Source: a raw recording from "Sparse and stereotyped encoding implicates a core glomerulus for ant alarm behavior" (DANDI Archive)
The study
The authors image odour-evoked calcium signals in the antennal lobe, the brain's first smell centre, of living clonal raider ants (Ooceraea biroi), and ask how alarm pheromones are represented across its glomeruli and how alike this is between individuals.

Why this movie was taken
It is one of many recordings, from the unilateral alarm pheromone set, in which ants received alarm pheromones, general odorants or paraffin oil (negative control). It was not chosen for what it shows. Here a worker 91-98 days into adulthood receives the alarm pheromone 6-methyl-5-hepten-2-one (12%) from 2.3 to 7.3 s. Olfactory sensory neurons express GCaMP6s (ObirOrco-QF2, 15xQUAS-GCaMP6s), brighter when calcium rises. Right antennal lobe; nominally up is lateral and right anterior, but the picture may be rotated or mirrored. Left panel: fluorescence, dim planes brightened up to 5-fold. Right panel: rise over the first two volumes, black 0% or less to white +524%; falls are not shown, and movement or depth drift can cause speckle, patches or bright edges. Two-photon maximum projection of 8 of 33 planes, 15 µm apart, 35-140 µm deep; sideways movement corrected, bleaching not. 40 volumes, about 1.2 s apart, 0-47.18 s; 0.385 µm per pixel.

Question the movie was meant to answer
Does calcium in the antennal lobe change when this odour is given, and if so where, when and for how long?

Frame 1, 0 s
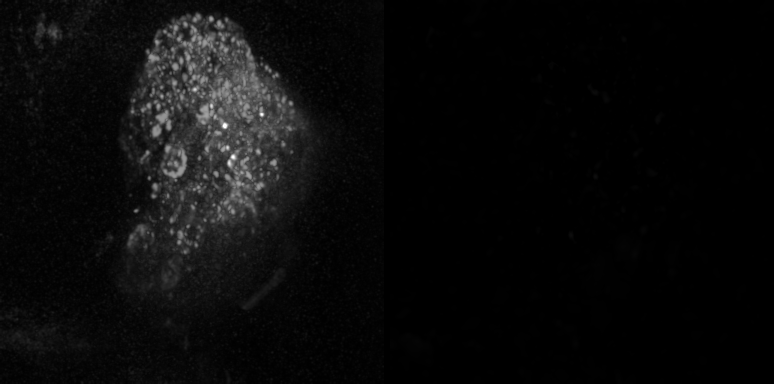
The scene is the antennal lobe of a live clonal raider ant worker, where olfactory sensory neurons from the antenna deliver smell information to the brain. Their axons sort by receptor type into glomeruli, about 500 in this species from other work, and contact projection neurons and local interneurons there. Only the Orco-positive sensory neurons carry GCaMP6s, so this movie reports their input, not the lobe's output. When an odorant opens receptor-Orco channels, the neurons fire, calcium enters their terminals and the sensor brightens. The experiment asks which glomeruli 6-methyl-5-hepten-2-one, an alarm pheromone, recruits, and whether that input is sparse or widespread.

No odour has arrived yet, so the lobe is at rest. Resting GCaMP6s outlines the lobe against the dark unlabelled brain. Many compact puncta, only a few micrometres wide, look too small to be whole glomeruli; they are probably swollen axon segments or terminals, though reporter aggregates or autofluorescent granules are possible. One ring about 12 µm across may be a glomerulus with sensory terminals around its rim. The change map is almost black, as expected because this volume helps define the baseline; its faint flecks are noise or slight movement. Brightness alone therefore says nothing yet about activity.

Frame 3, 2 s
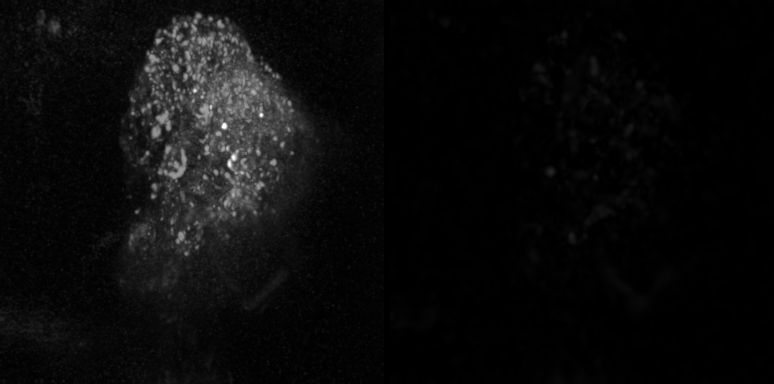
The lobe shows no convincing odour response yet. The stimulus begins at 2.3 s, about when this volume is acquired, so the pheromone has had little or no time to reach the antenna, open its receptors and drive calcium into the sensory terminals. What changes is mostly the tissue sampled: the ring-shaped possible glomerulus loses part of its rim, and neighbouring puncta appear or fade without a common direction. Between the first two volumes these structures were nearly stable.

The change map's weak patches are scattered across the lobe, and a faint V also appears beside the rod-like structure outside its punctate region. Together these suggest that the brain shifted slightly in depth, which sparse 15 µm sampling would exaggerate. Muscle contraction or haemolymph pumping could cause that, but neither is visible. A very early calcium rise in a few axons cannot be excluded; a genuine response should grow in the same place over the next volumes.

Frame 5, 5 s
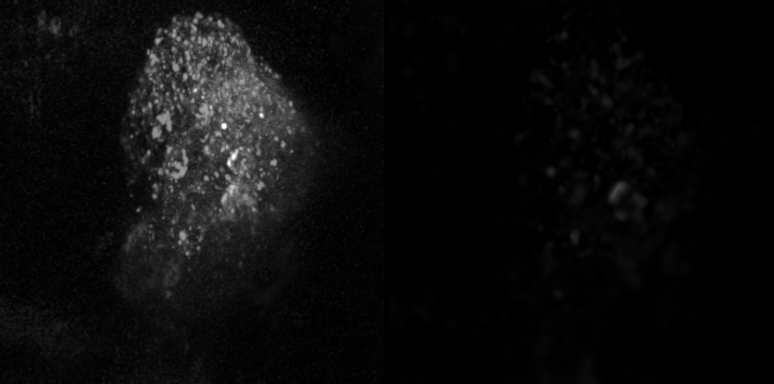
One small territory of sensory terminals brightens during odour delivery, but a calcium rise is only one of two readings. Just below the mid-lobe crescent, near the lower edge of the punctate tissue, a patch about 15 µm across stands out in the change map. It was not distinct at 4 s, so it appeared within one volume. Firing by sensory neurons of one receptor type whose axons converge there would fit. So would a depth shift: the patch is smooth neuropil with a bright crescent-shaped edge where mostly separate puncta lay before, as if a glomerulus had entered a sampled plane. A neural response should hold or grow here while the odour lasts, then decay.

The mid-lobe crescent itself is about 10% brighter than at 2-4 s, while most other areas of its size change by less than 4%. This is small, but it could be the start of input to that glomerulus if it keeps climbing. Elsewhere the lobe shows only weak, scattered specks, so recruitment looks sparse so far.

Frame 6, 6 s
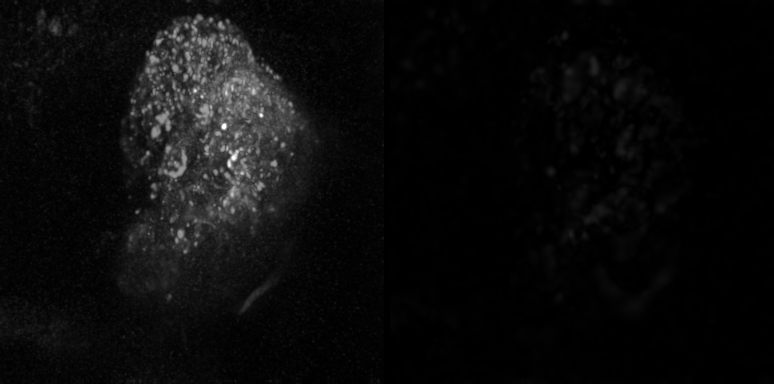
The patch below the mid-lobe crescent did not hold: it breaks into separate puncta and its rise nearly vanishes from the change map, although the odour stays on until 7.3 s. Receptor adaptation or presynaptic inhibition by local interneurons could cut sensory input, but GCaMP6s usually releases calcium slowly, so such a sharp loss makes tissue movement the stronger explanation.

Movement has independent support. The rod-like structure reappears outside the punctate region, again with a faint V in the change map, the ring-shaped possible glomerulus shows a different cross-section, and a thin curved fibre, perhaps an axon, comes into view near the lower border.

This depth resembles that at 1 s, when the rod was also sharp, so the two volumes can be compared. The mid-lobe crescent is about 9% brighter now than then, which keeps a small calcium rise in its sensory terminals possible, although some other areas of its size differ as much. A small oval patch in the upper lobe, only about 5 µm across, also brightens in this volume. Recruitment by the pheromone is not yet demonstrated.

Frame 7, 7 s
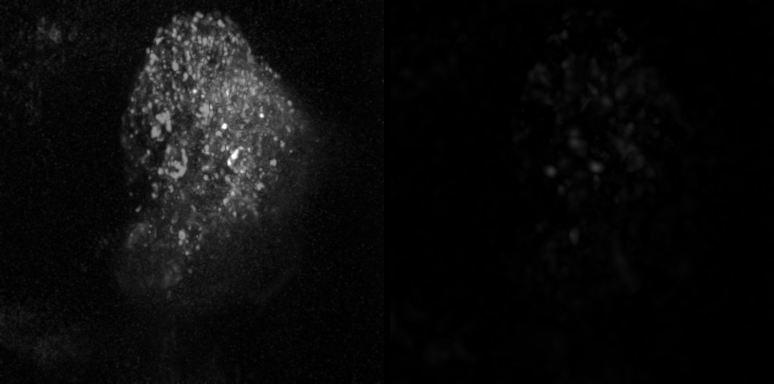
The mid-lobe glomerulus becomes the best candidate for recruited sensory input as odour delivery ends. Its bright crescent now extends into a nearly closed ring about 12 µm across with a granular core, and the territory is about 20% brighter than at 2-4 s, while most other areas of its size stay within about 6%. The climb was already faint at 5-6 s and the crescent keeps its place, which fits sensory terminals of one receptor type filling with calcium while the pheromone is present. A changed cross-section may add to it, and its rise is still weak in the change map.

Two isolated puncta also switch on within this volume, one between the two ring-like structures, roughly doubling its fluorescence, and one beside the other ring. They could be single axon swellings filling with calcium. A lone punctum is not a glomerulus, so the timing near the end of the odour may be chance.

Depth movement continues, since the rod-like structure vanishes again. The 5 s patch does not return with the rod's loss, so a simple back-and-forth shift does not fully account for that patch.

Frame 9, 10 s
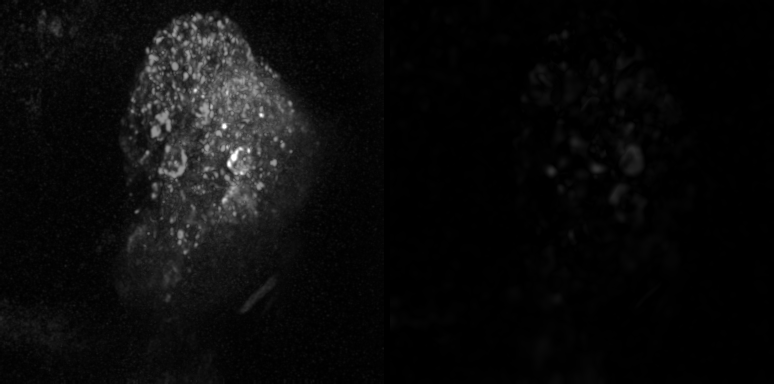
Calcium probably continues to rise in the sensory terminals of the mid-lobe glomerulus, which began brightening during odour delivery. Its granular core strengthens from a weak rise at 7 s to a distinct oval about 8-10 by 13-16 µm. The rise follows the whole glomerular outline, as terminals of shared receptor type loading together should. The rod-like structure is sharp now, as it was at 1 and 6 s, and at these three similar depths the glomerulus goes from baseline to about 9% and then 30% brighter. Fast depth movement should not produce that steady climb, though slow drift could. Published analyses of this species also take the response peak several seconds after the odour is switched on [PMC11265976], so this is not unusually late.

An arc of similar scale appears just below, where the tissue between the puncta turns more diffuse. It is the 5 s patch returning in the same place. Because it vanished between and comes back after the odour, it is more probably a neighbouring glomerulus re-entering a sampled plane than renewed input. The isolated punctum that lit up at 7 s stays bright but has begun to dim. The rest of the lobe stays unrecruited.

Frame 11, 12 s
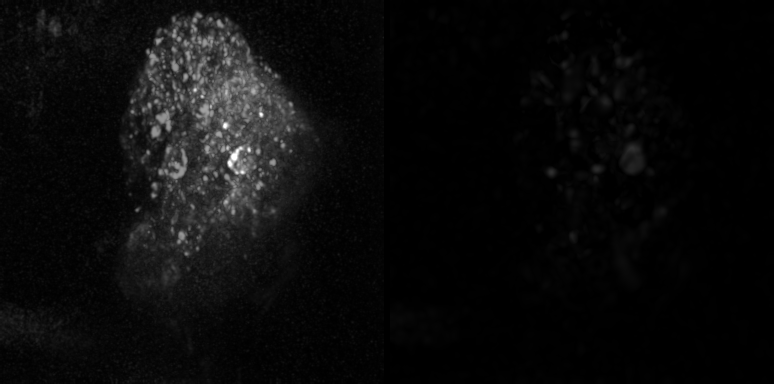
The two neighbouring territories part ways. In the mid-lobe glomerulus the rise persists and fills the core into a more even oval, about 5 s after the odour ended. Below it, the arc weakens at 11 s and is gone by 12 s, and its diffuse tissue breaks back into separate puncta.

The arc's loss within about a volume, with the structures beneath it replaced, suits a depth shift better than calcium clearing from sensory terminals. It outlasts the rod-like structure by one volume, so the two mark movement without being locked together. The oval survives both changes with its outline nearly fixed, so sustained calcium in terminals of one receptor type is the better reading there. Lingering odorant, prolonged firing or slow GCaMP6s decay could hold it up. A slow one-way drift bringing a denser level of this glomerulus into the sampled planes would look similar; gradual decay would favour calcium, a lasting plateau drift. Elsewhere only small spots appear, so any recruitment remains sparse.

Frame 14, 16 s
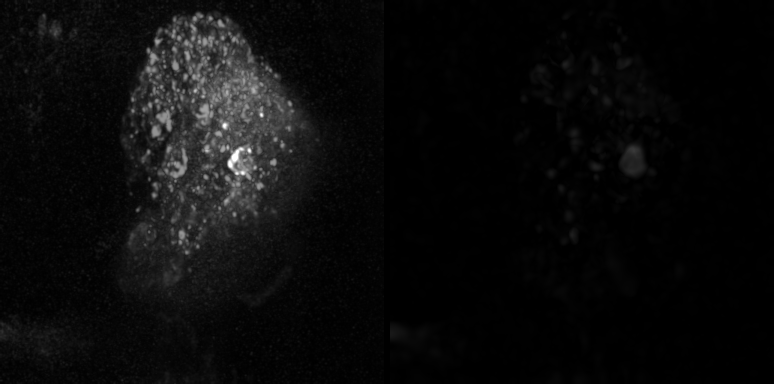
Calcium in the mid-lobe glomerulus probably stays elevated almost 9 s after odour offset. Its oval rise persists in every volume and looks slightly stronger and more evenly filled by 16 s, while the ring's outline barely changes. At 15 s the rod-like structure is sharp again, and at that depth the glomerulus is about 39% brighter than at 1 s, up from about 30% at 10 s. The climb therefore continues independently of fast depth movement.

Slow GCaMP6s decay alone cannot make a rise that still grows this late, so sensory terminals sharing a receptor type would need continued drive, from lingering pheromone or prolonged firing. In fruit flies, odour-driven calcium in sensory axons can also outlast the stimulus [PMC5960692]. Gradual drift into a denser part of the glomerulus remains the main alternative.

The arc below briefly returns at 13 s without a clear rod, then vanishes by 15 s as the rod reappears; such flicker suits movement better than calcium. The rest of the lobe shows only weak, unstable spots and the fading 7 s punctum, with no broad recruitment.

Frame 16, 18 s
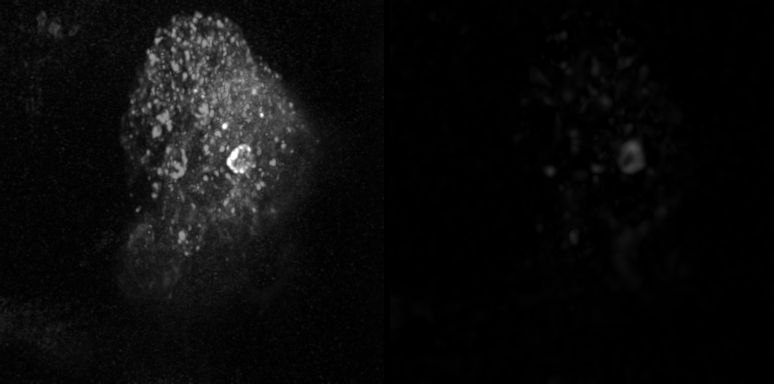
The mid-lobe glomerulus still carries the lobe's only coherent rise, nearly 11 s after odour offset, but its form changes abruptly. At 17 s the rise is a filled oval, as before; by 18 s it is stronger around the edge with a dim centre, and the gaps in the bright ring have largely closed.

In honeybees, sensory axon branches stay mainly in the outer part of a glomerulus [PMC4148592], so a rim-shaped rise could be calcium in terminals. Nothing about the stimulus explains a switch from core to rim within one volume this late, however. The rod-like structure, faint at 17 s, vanishes in the same step, and weak edges multiply among the puncta elsewhere. The sampled planes therefore probably cut this glomerulus at a new level. That fast shift adds a step to the slower climb seen since odour delivery; it does not explain the climb itself, so a sustained calcium rise beneath it remains likely. No decay has begun, and no other glomerulus is clearly recruited.

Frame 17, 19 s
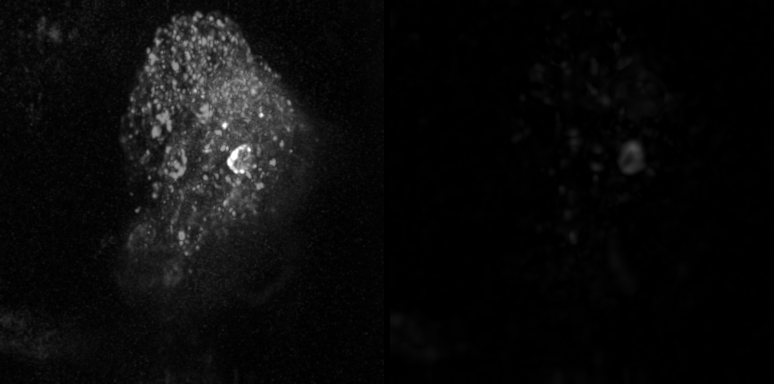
The mid-lobe glomerulus keeps the lobe's only coherent rise, about 12 s after odour offset, but that rise dims for the first time. It still forms an oval with a weaker centre, while the ring around it thins and reopens on the side it had closed at 18 s. Falling calcium in sensory terminals should dim the glomerulus without redrawing its outline, so a changed cross-section probably accounts for much of this loss. One dimmer volume is not yet the decay that would favour activity.

Other tissue supports continued movement. A thin curved fibre like the one at 6 s shows near the lobe's lower border, a faint rounded body appears there too, and the isolated spot beside the ring-shaped possible glomerulus disappears from the change map. The rod-like structure is only a faint smear, as in many intermediate volumes, so it is an incomplete guide to depth. No additional glomerulus is recruited.

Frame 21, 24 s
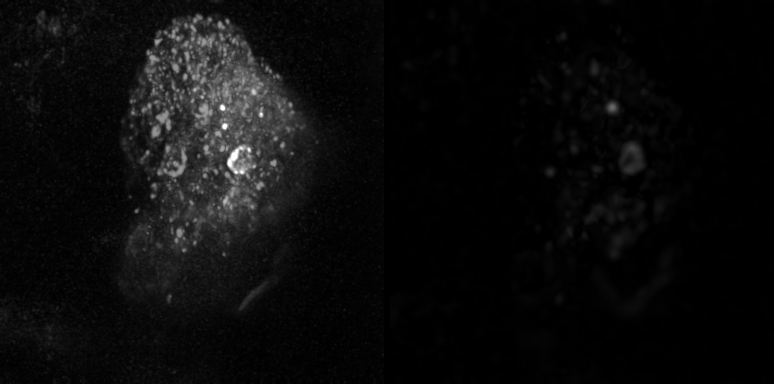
Calcium in the mid-lobe glomerulus probably begins a slow decline, about 17 s after odour offset. Its oval alternates between fuller and more hollow as its cross-section changes, but beneath that its mean rise slips from about 72% at 18 s to 57% at 24 s. The sharp-rod volumes at 21 and 24 s show the same direction at a similar depth, from about 48% to 44% brighter than at 1 s. The fall is still small, but it is the first loss without a matching change in cross-section, and a slow one-way drift into denser tissue would not predict it.

A single compact punctum nearby is new: it appears by 21 s, nearly triples its fluorescence by 22 s and then holds. It stays lit as the rod-like structure fades and returns, so calcium filling one axon swelling is more likely than a depth flicker. One isolated spot so late is weak evidence for a pheromone response.

Fast movement clearly continues. The rod sharpens at 21 and 24 s as the rounded body fades, and the reverse occurs at 22 s. The patchy rise below the glomerulus at 24 s arrives with the rod and V, so movement probably explains it. No new glomerulus is recruited.

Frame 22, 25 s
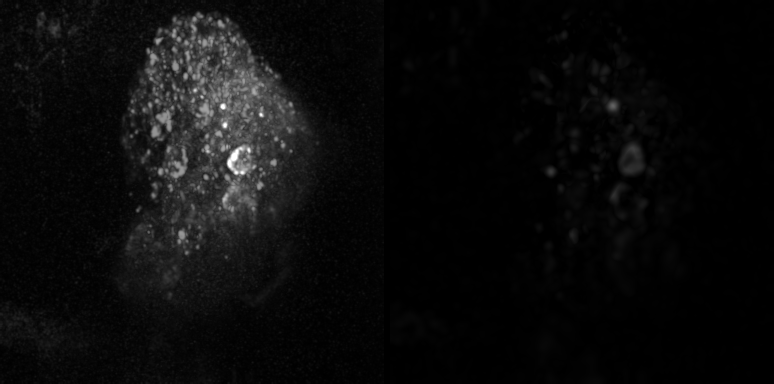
The lobe's sensory input shows no new recruitment about 18 s after odour offset; what changes is mainly the level at which its glomeruli are cut. The rod-like structure fades to a smear, the V leaves the change map, and the broad patchy rise below the mid-lobe glomerulus goes with them, which supports my reading of that rise as movement.

In its place, the tissue just below the glomerulus gathers into an arc with a bright edge, matching the patch at 5 s and the arc at 10 and 13 s. Its return so long after the odour suggests a neighbouring glomerulus whose rim repeatedly enters a sampled plane, rather than sensory terminals being driven again.

The mid-lobe oval and the compact punctum both keep their rise through this shift, the oval a little weaker than at 24 s and the punctum slightly past its peak. Fast movement explains neither well. The oval's slow fall since 18-21 s fits calcium leaving its terminals, although one small step cannot settle that.

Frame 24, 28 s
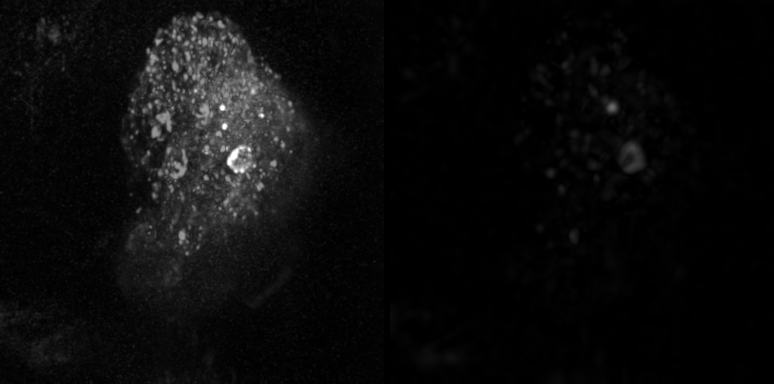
The lobe's sensory input gains no new glomerulus about 21 s after odour offset. The arc below the mid-lobe glomerulus lasts through 27 s, then breaks into separate puncta at 28 s as the rod-like structure returns as a dim smear. Calcium clearing from sensory terminals should dim that neuropil in place; here different structures replace it, so a depth shift explains the loss better.

That shift reaches beyond the lobe: weakly fluorescent tissue outside its lower border brightens in the same step and leaves a faint patch in the change map. A change shared with tissue outside the glomeruli points to whole-brain movement, perhaps muscular, rather than odour-driven firing.

The mid-lobe oval and the compact punctum survive again. The oval looks stronger than at 27 s because its rim is cut as at 18 s, but it is dimmer than in that similar view, about 63% against 72%, and the punctum is also below its peak. Slow calcium clearance fits both better than a plateau from drift. A second, much weaker punctum becomes distinct beside the glomerulus at 28 s, again alone and far from the stimulus.

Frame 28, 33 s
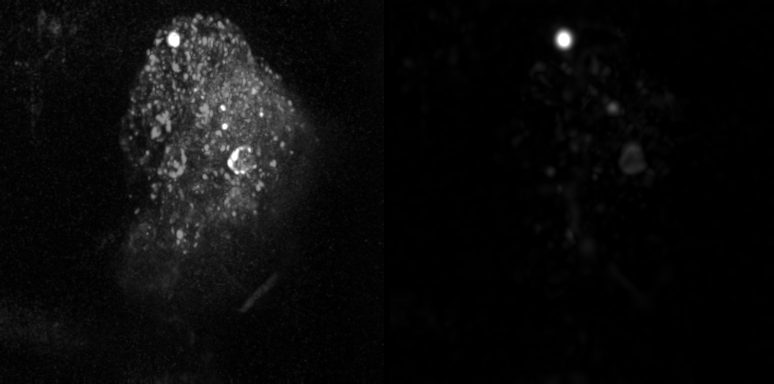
Calcium probably surges in one small cluster of sensory terminals near the lobe's upper, nominally lateral end. The spot, about 6-7 µm across, is absent at 30 s, distinct in the change map at 31 s and the strongest rise of the movie by 33 s. It could be a small glomerulus or a swollen group of axon terminals; sensory cell bodies lie in the antenna, so it should not be one of those.

A faint, broken streak through the lower and middle lobe switches on in the same volume, at 31 s, partly aligned with the spot. The shared onset suggests the supplying axons, though continuity is not resolved. The rod-like structure also sharpens by 33 s, so depth movement contributes, but earlier sharp-rod volumes lacked this spot.

Coming about 24 s after odour offset, the surge may be spontaneous firing; a link to the pheromone is unproven. The mid-lobe glomerulus keeps declining: at a similar sharp-rod depth it is now about 37% brighter than at 1 s, against 48% at 21 s. The compact punctum has also faded a little, as calcium clearing from both would predict.

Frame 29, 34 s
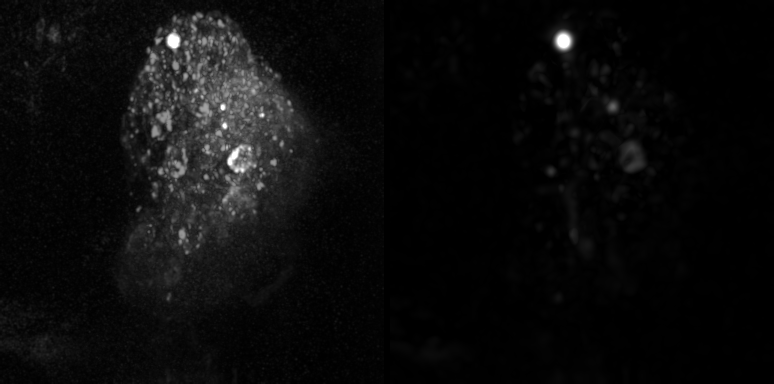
The small cluster of sensory terminals at the lobe's upper end stays strongly elevated, now about 26 s after odour offset. It keeps its place and looks slightly rounder, although the sampled level has clearly shifted: the rod-like structure fades to a smear, the arc below the mid-lobe glomerulus returns, and that glomerulus's ring fills in. Surviving such a shift makes a passing depth artefact less likely and favours high calcium, which slow GCaMP6s clearance would prolong. Its centre is saturated, so the peak cannot be read, but its saturated area has grown since 33 s, as it would if calcium were still climbing.

The faint streak through the lower and middle lobe also strengthens and looks more continuous, even as the rod fades. It could therefore be a bundle of active axons leading toward the cluster, but a gap still separates them. Neighbouring tissue shows only weak spots, so the activity is confined to one unit and is more probably spontaneous, or a sign of a stressed axon, than a late pheromone response. The mid-lobe glomerulus brightens again as its rim is recut, yet stays below its level in the similar view at 18 s, so its slow decline continues.

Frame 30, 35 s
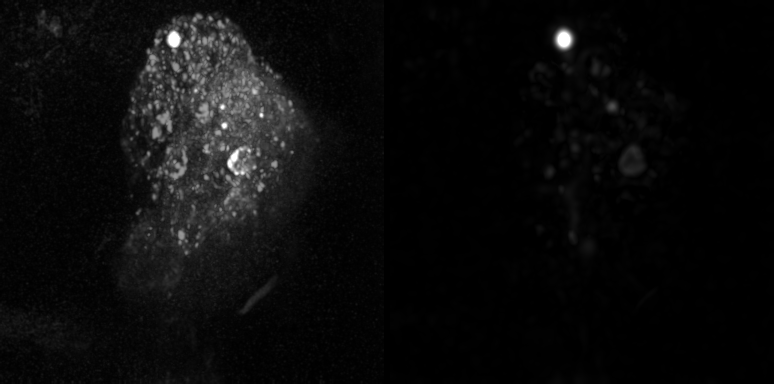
The cluster of sensory terminals at the lobe's upper end remains strongly loaded with calcium, about 28 s after odour offset. The sampled depth shifts back again, with the rod-like structure returning and the mid-lobe glomerulus's ring reopening on one side, yet the cluster stays put. It has now stayed bright with the rod sharp, smeared and sharp again, so back-and-forth movement explains it poorly. Its saturated area grows slightly again, to its largest so far, which suggests that calcium is near its peak, though the centre's true level is hidden. A bright object brought in by slower drift is harder to exclude.

The faint streak through the lower and middle lobe persists but dims slightly. Its onset matched the cluster's, but without a visible link its role as a supplying axon bundle remains a guess. No neighbouring territory joins in, so the activity does not spread like recruitment by an odour. The mid-lobe oval persists and looks more evenly filled. At this sharp-rod depth it is about 30% brighter than at 1 s, well below the 48% at 21 s, which is the slow decay expected of a waning response.

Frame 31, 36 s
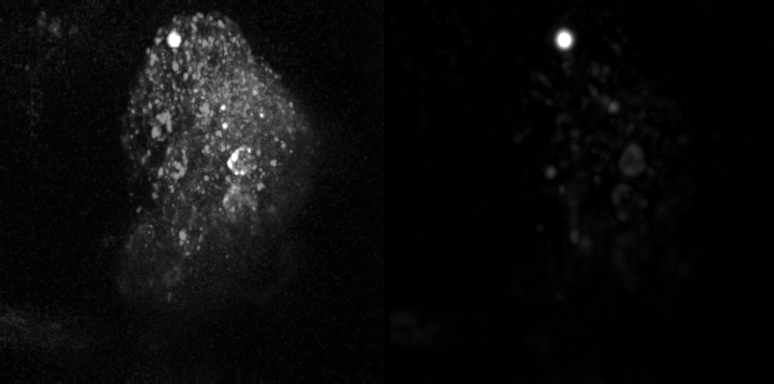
The sensory terminals in the upper-end cluster still hold high calcium about 29 s after odour offset, 5 s after the cluster first became distinct. The cluster looks slightly smaller and rounder than at 35 s, which could be the start of calcium clearance. Its centre is still saturated, however, and a one-volume change this small is within the effect of a depth shift.

Such a shift clearly occurs. The rod-like structure disappears, the rounded body faintly returns near the lower border, weak tissue outside the lobe brightens, and the arc-shaped neuropil below the mid-lobe glomerulus re-forms. This repeats the 25 and 34 s pattern, so the arc is more probably a neighbouring glomerulus re-entering the sampled planes than renewed input.

The faint streak keeps about the same strength, so it still accompanies the cluster without proving that it supplies it. The mid-lobe oval and compact punctum stay raised, though both are clearly below their peaks, and no broader recruitment appears.

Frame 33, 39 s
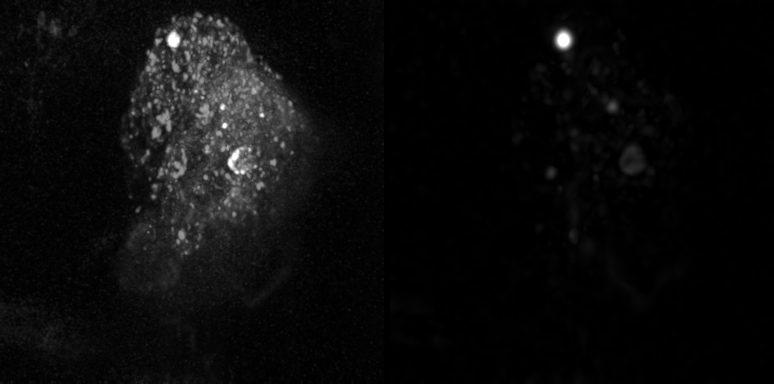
The sensory terminals in the upper-end cluster still hold high calcium about 32 s after odour offset, 8 s after the cluster first became distinct. Its saturated area has shrunk by roughly a quarter since 35 s, which fits early calcium clearance better than one small step did at 36 s, but the centre is still saturated and a depth shift could trim its edge. No neighbouring glomerulus has joined it, so confined spontaneous activity remains more likely than a pheromone response.

The brain does shift. The arc of neuropil below the mid-lobe glomerulus weakens at 38 s and breaks up by 39 s, while a faint rod-like structure and its V return and the weak tissue outside the lobe fades. The arc's loss therefore should not be read as falling sensory input.

The mid-lobe oval becomes slightly more even and the compact punctum persists. Both have lost part of their peak rise, the oval nearly half, over more than 15 s and through several shifts of depth. Slow calcium clearance is therefore the likelier reading, with drift a possible contributor to the oval's long tail.

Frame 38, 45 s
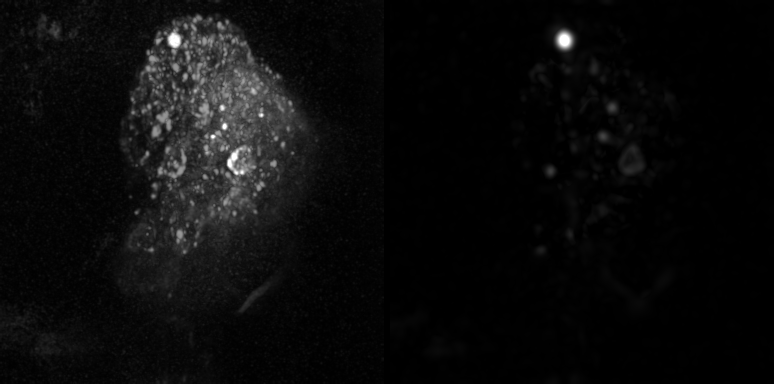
The sensory terminals in the upper-end cluster still hold high calcium about 38 s after odour offset and 14 s after the cluster first became distinct, but calcium is probably clearing slowly. Its saturated area is now about half that at 35 s, despite the changing depth. The centre is still saturated, so the true fall cannot be measured. So slow a loss suggests continued firing or poor calcium removal, perhaps in a damaged axon, rather than one brief burst. The faint streak has also faded since 34 s, roughly alongside the cluster, which keeps a supplying bundle possible.

Isolated puncta continue to switch on. One appears by 44 s near the lower end of the lobe, and another at 45 s between the mid-lobe glomerulus and the bright puncta above it. They could be single axon swellings filling with calcium, but the rod-like structure sharpens as the second appears, so depth movement may have revealed it.

The arc below the glomerulus re-forms at 40 s and then breaks up, as in earlier shifts. The mid-lobe oval persists, but at a similar sharp-rod depth its rise is only about half that at 21 s, consistent with slowly waning input. No broader recruitment appears.

